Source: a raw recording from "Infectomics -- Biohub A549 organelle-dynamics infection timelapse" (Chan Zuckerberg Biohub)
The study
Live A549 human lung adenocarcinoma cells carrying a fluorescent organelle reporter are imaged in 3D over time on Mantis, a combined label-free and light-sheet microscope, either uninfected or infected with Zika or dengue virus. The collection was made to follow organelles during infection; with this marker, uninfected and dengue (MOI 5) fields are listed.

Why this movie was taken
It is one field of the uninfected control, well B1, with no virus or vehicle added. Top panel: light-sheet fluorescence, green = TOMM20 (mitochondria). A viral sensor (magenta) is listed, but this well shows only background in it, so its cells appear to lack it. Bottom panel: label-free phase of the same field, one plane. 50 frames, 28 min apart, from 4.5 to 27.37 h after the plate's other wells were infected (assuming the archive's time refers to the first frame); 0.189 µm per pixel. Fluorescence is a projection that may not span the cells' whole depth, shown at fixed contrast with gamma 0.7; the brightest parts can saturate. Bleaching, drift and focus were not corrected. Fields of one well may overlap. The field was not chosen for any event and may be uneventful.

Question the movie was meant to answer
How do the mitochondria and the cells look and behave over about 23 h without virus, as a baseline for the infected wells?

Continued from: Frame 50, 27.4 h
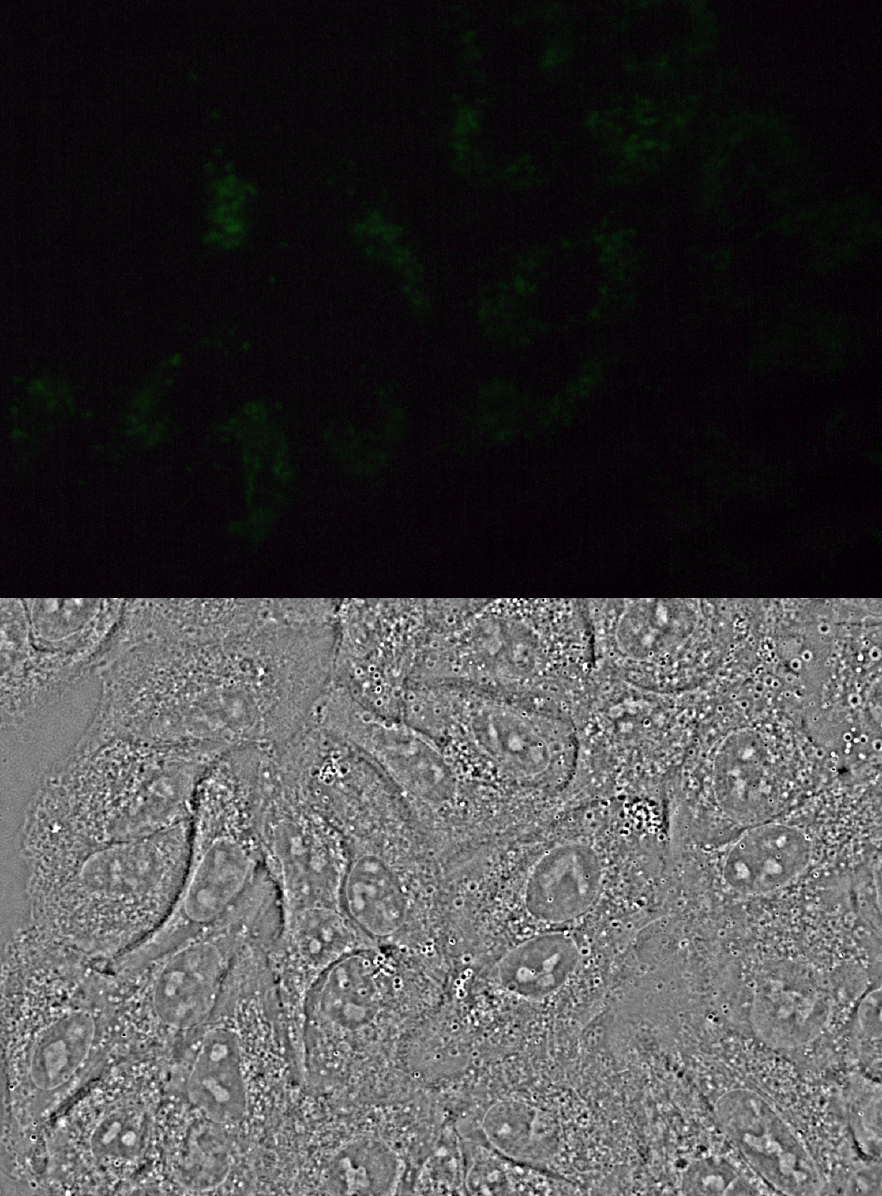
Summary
A549 cells grew here as an adherent epithelial island that turned into a nearly continuous sheet. Between 4.5 and 25.5 h about fifteen cells visibly divided, plus two cut by the field's edge, several in clusters (6.4–8.7 h and 21.3–24.1 h). Each rounded on retraction fibres, split within about an hour and re-spread, usually within two, though a few daughters stayed compact for three to four hours after rounding. Spreading daughters and advancing lamellae closed most gaps.

TOMM20 showed mitochondria around interphase nuclei as rings, crescents and outward tubules, probably arranged by microtubule transport and nuclear movement. In bright mitotic cells they became short, scattered pieces (17.6 h) that both daughters inherited. CDK1-driven Drp1 fission, known from other cells [PMC10378656], would explain this. Some daughters regained tubules within one frame, while others kept short pieces for an hour or more. In one pair that first looked unequal, the two TOMM20 signals became similar once both daughters were flat (20.8 h). Crescents opened and closed reversibly. Nearly dark cells divided on a similar schedule, and dim parents gave dim daughters. TOMM20 signal collapsed in every cell at 27.4 h while phase stayed normal. Two other fields of this well and a dengue-infected field dimmed at the same frame, so this was an imaging failure.

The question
The movie answers this partly. It clearly shows that uninfected cells stay attached, divide and rearrange their mitochondria: intact nuclei persist from 4.5 to 27.4 h, and no clear death was seen. Rounding, blebbing, fragmentation at mitosis (17.6–18.5 h), perinuclear crescents (12.4 and 17.6 h) and temporary gaps (22.7–24.1 h) all occur without virus, so none alone should be read as a dengue effect. Mitochondrial length needs most care, because in A549 cells dengue protease cleaves mitofusins and cells expressing it have short mitochondria [PMC4696832]. It gives no full quantitative baseline. It is one field, reporter level varies greatly, the projection can miss mitochondria in rounded cells, 28-min steps skip fusion, fission and transport, focus blurred 25.0 h, and 27.4 h is unusable. TOMM20 does not report mitochondrial function.

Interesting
1. Mitochondria in abutting cells often gather away from the neighbour's nucleus, then return (12.4, 17.6 and 20.8 h). Nuclear crowding or centrosome position could set this polarity. The pattern is fairly certain, the cause is not. Label centrosomes and microtubules, and compare isolated cells with micropatterned pairs.

2. The binucleate cell never divided while its neighbours did, and kept mitochondrial threads between its nuclei until at least 26.4 h. It could be arrested after failed cytokinesis, through p53 activated by extra centrosomes [PMC5287111], or simply be slow. Other work found that failed cytokinesis alone does not arrest fibroblasts [PMC554097]. I am confident it did not divide, but one cell cannot show arrest. Follow many binucleate cells with a FUCCI reporter, with and without p53.

3. Mitochondrial segments measure about a tenth shorter after 22.7 h than at 9.6–13.4 h, with falls of about 5–14% in three other uninfected fields. Recent division, crowding or light stress could contribute. My confidence is low to moderate, because crowded networks are hard to separate and cell age differs. Measure length against time since division, varying light dose and density.

